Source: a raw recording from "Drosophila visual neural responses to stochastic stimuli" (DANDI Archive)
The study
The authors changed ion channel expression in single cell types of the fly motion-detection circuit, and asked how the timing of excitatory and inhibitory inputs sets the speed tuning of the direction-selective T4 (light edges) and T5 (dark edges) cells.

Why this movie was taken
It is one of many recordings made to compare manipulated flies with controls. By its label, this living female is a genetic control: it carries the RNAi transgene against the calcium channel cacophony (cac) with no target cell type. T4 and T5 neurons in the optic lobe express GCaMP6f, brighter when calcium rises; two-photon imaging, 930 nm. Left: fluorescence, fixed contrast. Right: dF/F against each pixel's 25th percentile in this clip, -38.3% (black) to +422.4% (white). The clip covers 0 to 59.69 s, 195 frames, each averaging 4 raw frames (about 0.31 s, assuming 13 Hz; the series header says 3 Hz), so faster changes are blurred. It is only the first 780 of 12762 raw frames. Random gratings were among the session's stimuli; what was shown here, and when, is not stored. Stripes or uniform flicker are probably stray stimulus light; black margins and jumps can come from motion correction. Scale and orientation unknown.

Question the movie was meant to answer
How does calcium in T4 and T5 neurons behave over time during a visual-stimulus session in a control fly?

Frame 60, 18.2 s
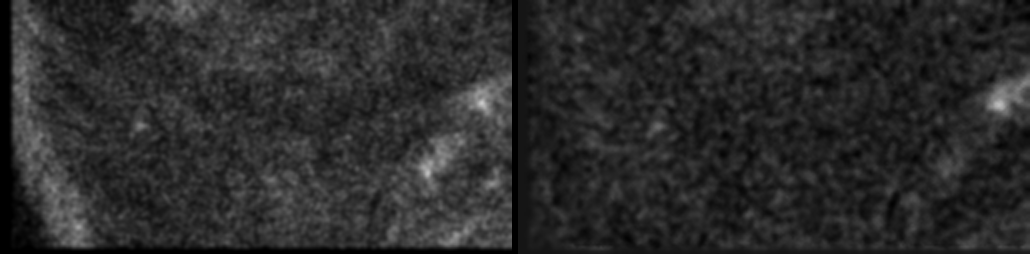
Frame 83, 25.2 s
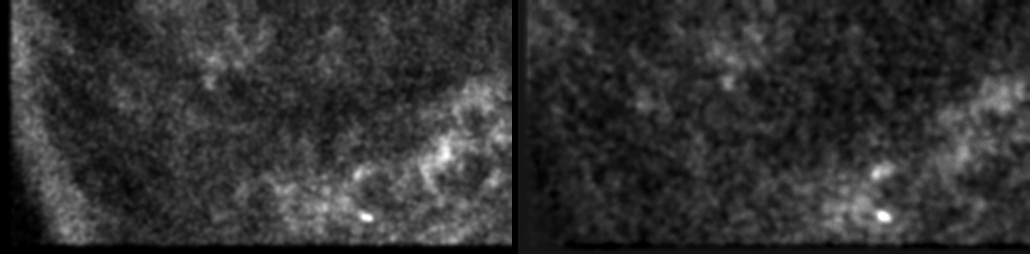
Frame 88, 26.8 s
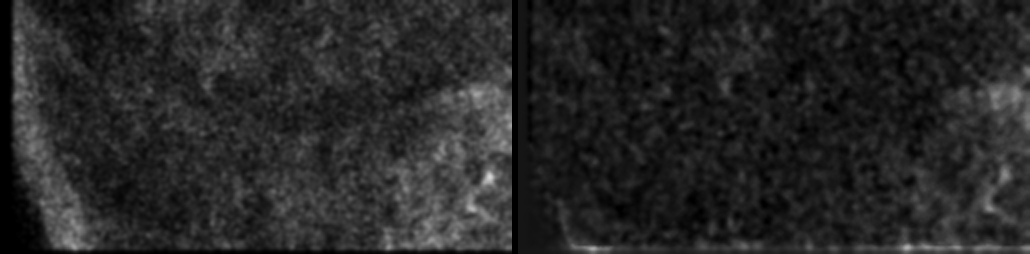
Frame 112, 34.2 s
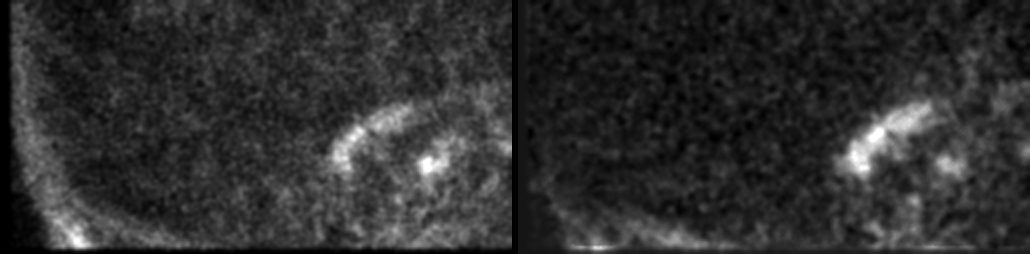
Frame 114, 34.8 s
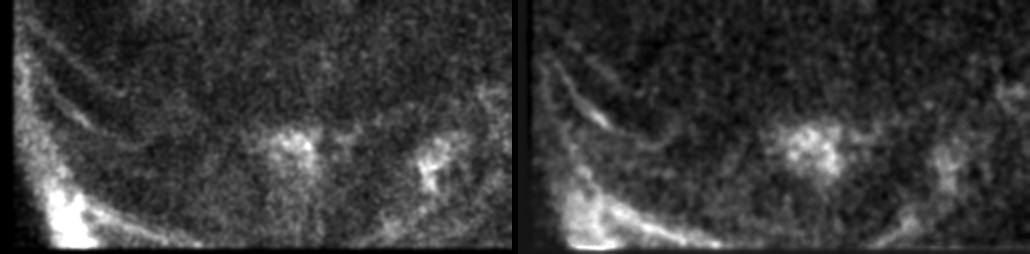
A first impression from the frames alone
Lingering T4/T5 activity fills the intervals after the brightening bouts but is nearly absent after the darkening bouts. Seen: after bout 1, two far sites stay raised from 15.1 to about 18 s. After bout 3, a far group lasts to about 41 s, and an oblique patch and cropped-edge lobes remain to about 45 s. After bouts 2 and 4, by contrast, the array falls near baseline (about 28-32.6 s and 52-57 s), with only faint exceptions. The notes report that background fluorescence rises in bouts 1 and 3 and falls late in bouts 2 and 4, so the active gaps appear to be the bright-screen gaps. Inference: T4 cells, or their inputs, may be tonically or spontaneously active on a bright screen, or small retinal or body movements may sweep a static bright pattern over single receptive fields. Either would add to the edge response and shift the apparent baseline when speed tuning is compared between genotypes. Only two gaps of each kind are seen, so this could be chance.

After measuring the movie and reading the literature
A few spots fade slowly after brightening bouts
In one fly, three hand-picked spots in the motion-detecting tissue faded over seconds after the screen seemed to brighten but within about a second after it seemed to darken; most of the tissue showed no such difference and the other control flies did not repeat it.

The difference the first reader described is present at the sites named, but not across the tissue. Among all responsive patches, 22 of 327 kept more than a fifth of their peak 3-6 s after the brightening bouts, and 14 of 207 after the darkening bouts: 6.7% and 6.8%. Patches responding to both bouts of a cycle show no advantage for brightening. 'Fills the intervals' is therefore too strong.

Four waves cross the T4/T5 array, left to right in bouts 1-2 and right to left in bouts 3-4, with similar timing in the usable other flies, so they follow the stimulus. Background light rises with bouts 1 and 3 and falls with 2 and 4. Bright and dark holds are a reasonable inference, but no stimulus log is stored.

With each frame's median subtracted, the far patch averages 171 and 79 units in the two presumed bright gaps against 7 and -11 in the dark gaps, and the edge lobe 116 and 208 against -15 and 12. The far top does so only in the first cycle, and the oblique patch is weak. Of nine traced sites, five are higher in both bright gaps and four are not. At three sites, chosen because they lingered, fitted decay is 1.6-11.1 s after bouts 1 and 3 (6 of 6 fits) and 0.4-1.0 s after bouts 2 and 4 (6 of 6), though several fits are not clean decays. Indicator decay alone would not give both unless different cells at a site respond. Four-frame averaging cannot make tails this long; the short excerpt, two gaps of each kind, leaves chance open.

Replication is poor. None of three other control recordings clearly repeats it: one is reversed, one mixed, one untestable. Both CT1 cac-RNAi flies favour bright gaps by mean excess, but one reverses by event rate in its first cycle. Dark-gap patches linger in three flies near 25-31 s.

Eye or body movement gets little support in this movie: distant patches do not fluctuate together, and published retinal saccades drive downstream cells only weakly, with opposite sign, on a uniform screen. A reversible depth change is not excluded, as the static pattern differs slightly between bright and dark gaps.

Nearest known is Mi1 calcium that holds a plateau during light, with T4 thought to be shunted in the dark. Ordinary ON-pathway physiology at a few sites and chance or selection are about equally likely. Cell type, screen state and mechanism are untested. The source paper could not be opened.

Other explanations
1. Chance, site selection or fly-specific ongoing activity unrelated to luminance, about 35%. For: equal population fractions, a reversed control, two gaps of each kind, dark-gap activity in rec_15982628, rec_15982367 and rec_15982728 near 25-31 s and in rec_15982665 near 51-53 s. Against: far patch and edge lobe repeat in both cycles of this movie.

2. A local stimulus difference (static border, or an edge slowly crossing these sites' view), about 20%. For: the far sites come last in the left-to-right sweep and rise again from about 21.5 s, before most of the array. Against: in bout 3 they respond first (33-34 s), yet still fade slowly.

3. Eye or body movement, about 5%. For: in rec_15982367 active signal correlates with vertical image shift in both bright gaps (r 0.67, 0.47). Against, in this movie: distant active patches do not fluctuate together (0.04 and -0.03; shuffled 0.11 and -0.02), and signal does not follow frame-to-frame shift (r -0.23, -0.11). HS/VS responses to retinal saccades are weak and of opposite sign on a uniform or dark screen. At 0.31 s per frame, brief events could be missed.

4. Depth change or stray light, about 5%. For: static pattern correlates 0.80-0.89 between bright and dark gaps but 0.93 between dark gaps, and the off-tissue corner rises less (17, 23 units) than tissue (33-43), so the added light is not shown to be uniform (the corner may be clipped or blank). Against: the rise barely depends on brightness (slope 0.11, -0.02) and was subtracted; shifts are mostly under 1.5 px.

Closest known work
PMC13211874 (opened, passages) is nearest: C2, C3 and Mi1 GCaMP6f peaks, then holds a plateau during light and returns to baseline at light offset; control T4 responses to full-field ON steps are small (mean 0.19 dF/F) and grow when C2 or C3 is blocked. Same: sustained ON-pathway calcium in light. Differs: T4's inputs and full-field flashes. Left as new, if real: seconds-long tails at a few T4/T5 sites after a moving edge.

PMC8891015 (opened, passages): continuous Mi9/glutamate activity in darkness clamps T4 near the chloride potential. Predicts T4 more excitable in light; electrophysiology, no between-stimulus calcium.

PMC10103069 (opened, passages): retinal saccades drive HS/VS with a stationary grating; weak, opposite-sign response on a uniform or dark screen. Downstream cells; speaks against the movement reading.

PMC6917495 (opened, passages): T5 responses to long flashes plateau on the leading side and decay on the trailing side. Dark flashes, whole-cell.

PMC10115446 (opened, passages): nothing close. PMC5582866, PMC8371135, PMC11450186: abstracts only.

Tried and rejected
- A general T4/T5 rule: rejected by equal lingering fractions, 22 of 327 against 14 of 207, and paired ratios. The measure is not blind: in rec_15982367 it gives 0.41 against 0.07 in cycle 1 (14 patches), though 0.04 against 0.10 in cycle 2 (19).
- Paired cycles elsewhere (brightening against darkening): rec_15982628 0.14/0.15 and 0.03/0.14; rec_15982665 0.07/0.07 and 0.04/0.08; rec_15982728 0.40/0.39 and 0.03/0.11. None favours brightening in both cycles.
- Whole-frame bright-pixel counts: confounded in dark gap 1 by the lower-left band.
- Stray light, shot noise, lateral motion: not sufficient at the named sites.
- Averaging and excerpting: 4-frame averaging (0.31 s) cannot make seconds-long tails, but the 0.4-0.5 s taus are near its limit. The dF/F panel's 25th-percentile baseline lies largely in dark stretches and overstates bright gaps, so it was not used. Only 780 of 12762 raw frames are seen, so chance from the excerpt is open. It is a single plane. About 0.02% of pixels reach the display ceiling.
- rec_15982591: too much motion.

